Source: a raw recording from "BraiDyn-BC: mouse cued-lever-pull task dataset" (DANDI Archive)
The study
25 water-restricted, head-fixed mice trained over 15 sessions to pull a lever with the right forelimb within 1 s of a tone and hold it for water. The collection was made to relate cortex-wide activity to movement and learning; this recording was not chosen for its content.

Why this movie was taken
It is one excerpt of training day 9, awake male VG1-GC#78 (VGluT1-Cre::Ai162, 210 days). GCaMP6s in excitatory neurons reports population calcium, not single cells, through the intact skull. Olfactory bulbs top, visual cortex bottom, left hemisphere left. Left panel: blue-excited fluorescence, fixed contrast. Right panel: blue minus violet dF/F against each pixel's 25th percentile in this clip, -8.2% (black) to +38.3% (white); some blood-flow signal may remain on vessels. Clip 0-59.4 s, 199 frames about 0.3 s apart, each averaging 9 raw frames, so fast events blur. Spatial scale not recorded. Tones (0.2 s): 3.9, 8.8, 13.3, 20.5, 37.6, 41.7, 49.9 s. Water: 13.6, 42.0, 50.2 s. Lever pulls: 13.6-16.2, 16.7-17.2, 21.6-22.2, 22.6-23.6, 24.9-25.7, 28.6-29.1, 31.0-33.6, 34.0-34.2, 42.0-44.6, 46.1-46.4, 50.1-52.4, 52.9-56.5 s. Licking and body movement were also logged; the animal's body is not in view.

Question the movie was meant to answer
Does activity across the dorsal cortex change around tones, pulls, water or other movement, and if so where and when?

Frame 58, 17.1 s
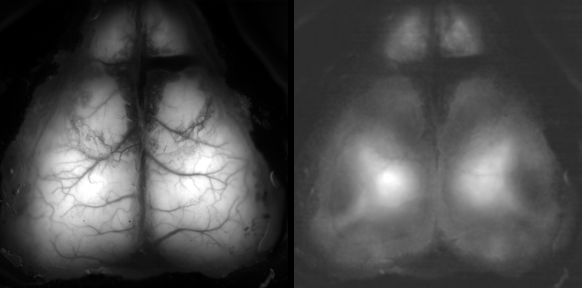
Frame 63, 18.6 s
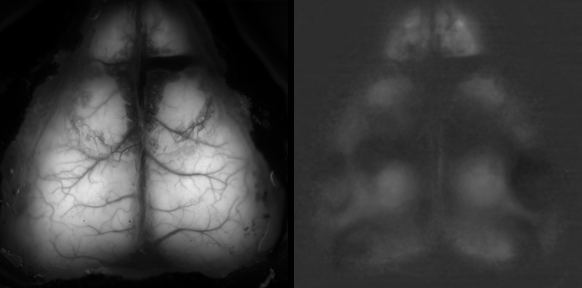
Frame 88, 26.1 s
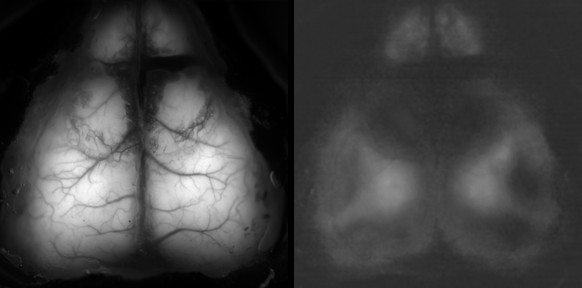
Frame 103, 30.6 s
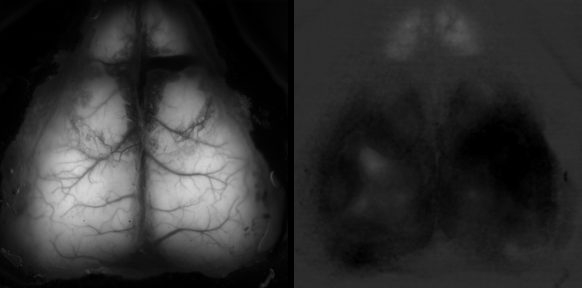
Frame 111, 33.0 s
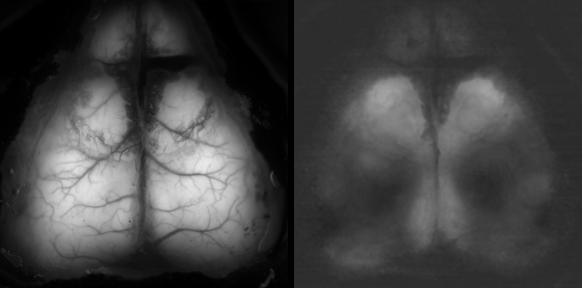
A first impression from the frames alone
Frontal activity returns about 2-3 s after lever release, and the next tone also seems timed to release. Each logged pull bout followed by a pause over 1.5 s is followed by a frontal rise. Releases at 17.2, 25.7, 29.1, 34.2, 46.4 and 56.5 s precede frontal activity noted at 19.5, 27.6, 30.9, 36.9, 48.3 and 59.1 s, a lag of about 1.8-2.7 s, sometimes with a weaker start earlier. In the log, three tones follow the last release by 3.3, 3.5 and 3.4 s (17.2 to 20.5, 46.4 to 49.9, 34.2 to 37.6). The notes treat pre-tone frontal activity as independent of the cue. If a lever-free period sets the tone time, a day-9 mouse could anticipate it, so 'before the tone' would not mean 'unrelated to the task'. Plain stillness after release is the main rival. The 11.4-12.3 s and 55.5 s surges had no recent release, so this cannot explain all of them.

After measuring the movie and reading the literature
Frontal share of activity rises after lever release
In one one-minute clip the front of a mouse's cortex became more active about two seconds after each of five lever releases, but in the other movies mostly the rest of the cortex went quiet instead, and the next tone comes 3-4 seconds after release because the task is programmed that way, so expectation of the tone is not shown.

Two claims were made: frontal motor cortex becomes active about 2-3 s after lever release, and the next tone is timed to release, so a trained mouse could expect it. The decisive tests (whole sessions, finely matched movement, randomised delays) could not be run here.

The tone claim is right and already printed. Methods give a random 3-4 s interval, extended by another 3-4 s after a pull. In three clips of this mouse, 12 of 12 testable tones came 3.3-3.9 s after release.

The frontal claim is partly right. In the main clip raw frontal activity rises from just after release to 1.8-2.7 s in 5 of 5 usable pauses (5.2 points, p=0.044), once frames near the next pull are removed. Its level there is not unusual for the clip (p=0.20), the lag varies from 1.8 to 3.9 s, and similar surges occur at other times. Frontal activity relative to cortex rises more (12.6 points), but mostly because the rest of cortex falls by 7.4. That is what repeats: the relative rise is significant in 3 of 5 other movies, a raw frontal rise in none.

Why? The best reading is that limb and other cortex goes quiet as movement ends. In the main clip relative frontal activity is high whenever the limb signal is low, even with the lever held, and after removing limb, bulb and load signals nothing locked to release remains across six movies (p=0.67). Several results count against a simple version. The main clip keeps a relative residual (p=0.017). Of three limb-signal falls there that were outside a post-release pause, only one had a clear frontal rise. Raw frontal activity goes up with the limb signal in 4 of 6 movies, and the negative relative correlation is partly built in by the subtraction. The nil residual is weak, because 4-point bumps were found in only 2 of 6 movies. Preparation of the next pull probably contributes, but peak timing is not decisive.

Tone expectation is not shown. Day 1 has the relative rise in 11 of 11 pauses, and two of the three tones in question were missed. Raw frontal level was higher in tone-ended pauses, but these are longer and unmatched; relative level did not differ.

Averaging and baseline choice could not create the rise; a one-minute excerpt could create an apparent fixed lag. The nearest opened paper reports increased anterior M2 activation in the 3 s after spontaneous walking stops (PMC10120783), and a lever study excluded pulls within 15 s because repeated pulls shape wide-field rhythms (PMC9671502). What remains is a caution: in this task, 'before the tone' after a pull also means '3-4 s after release'.

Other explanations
(1) Arithmetic only: a falling cortex mean raises the difference. Shown to be most of the effect: cortex mean falls in nearly all pauses of the other four task movies (0 of 7, 0 of 11, 0 of 12, 1 of 8 up) while raw frontal does not rise significantly. Not sufficient for the main clip, where raw rises in 5 of 5. As a major part: 0.7.
(2) Preparation of the next pull. For: raw frontal rise at pull onset in 5 of 6 movies (p<=0.03; sixth p=0.23); 60% of relative peaks in 60 pauses fall within 0.6 s before the next pull against 27% by chance. Against: latency slopes are 0.56 raw and 0.74 relative where randomly placed peaks give about 0.5, and about 0.4 in the main clip (n=6); the 19.5 s surge precedes a pull by 2.1 s. As a contributor: 0.4.
(3) Learned expectation of the tone. For: the rule permits it; surges at 19.5, 36.9 and 49.8 s precede tones; in a comparison of 22 pauses, raw level 1.8-3 s after release was higher in the 11 ended by a tone (mean z about -0.05) than in the 11 ended by a pull (about -0.64), mostly from day 1. Against: relative level shows no such excess within any of the three clips; pull-ended pauses are shorter and not matched; day 1 shows the relative rise in 11 of 11; two of the three tones (20.5, 37.6) were missed. 0.08.
(4) A stop signal in secondary motor cortex. Fits published post-stop data; not testable here. 0.1.
(5) Blood-flow or display artefact. Surges are bilateral, sharp, visible in blue fluorescence and without a vessel pattern at the frontal areas. 0.05. Nine-frame averaging blurs times by about 0.3 s, and the fixed per-pixel baseline cannot create a within-clip change; neither could produce the rise. The one-minute excerpt could produce an apparently fixed lag from few events.

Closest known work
Nearest: PMC10120783 (opened, passages): wide-field calcium imaging, head-fixed mice; in the 3 s after spontaneous walking stops, a unique increase in anterior M2 activation. Same: anterior frontal activity after a self-initiated movement ends. Differs: walking, Thy1-GCaMP6f, compared with rest, no task timer. Left as new: only the lever-release version in one clip.
PMC12307678 (source, opened): states the timer rule; pull-onset alignment only.
PMC9671502 (opened, passages): wide-field imaging of self-initiated lever pulls with a 3 s lockout; mice move less before pulls, four of six learn the 3 s; recent repeated pulls likely enforce the oscillations, so a 15 s exclusion was used. Same: previous-pull/next-pull confound and a learned 3 s interval. Differs: no tones.
PMC9018678 (opened, passages): M2 represents elapsed time and recent experience and M2-striatal activity ramps before self-paced presses. Differs: no cue timer; photometry for the M2-striatal data.
PMC13738511 (only abstract available): phase of spontaneous cortex-wide rotation at a randomly timed cue predicts pulling; whether it uses this dataset is unknown.

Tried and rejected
Could not be run: whole-session averages, finer stillness matching, task code, randomised delay. Run: circular shifts, with and without frames near the next pull; regression on limb, bulb and load signals; injected bumps, poorly detected below 6 points; pull-onset positive control, 5 of 6; release versus next-pull latency, not decisive; limb-signal falls without release, mixed; tone-ended versus pull-ended pauses, no relative difference, raw favours tone-ended but unmatched. Dropped from the first version: repeat in 4 of 5 movies (now 3 of 5), the rest session as a clear repeat, and movement suppressing frontal cortex.

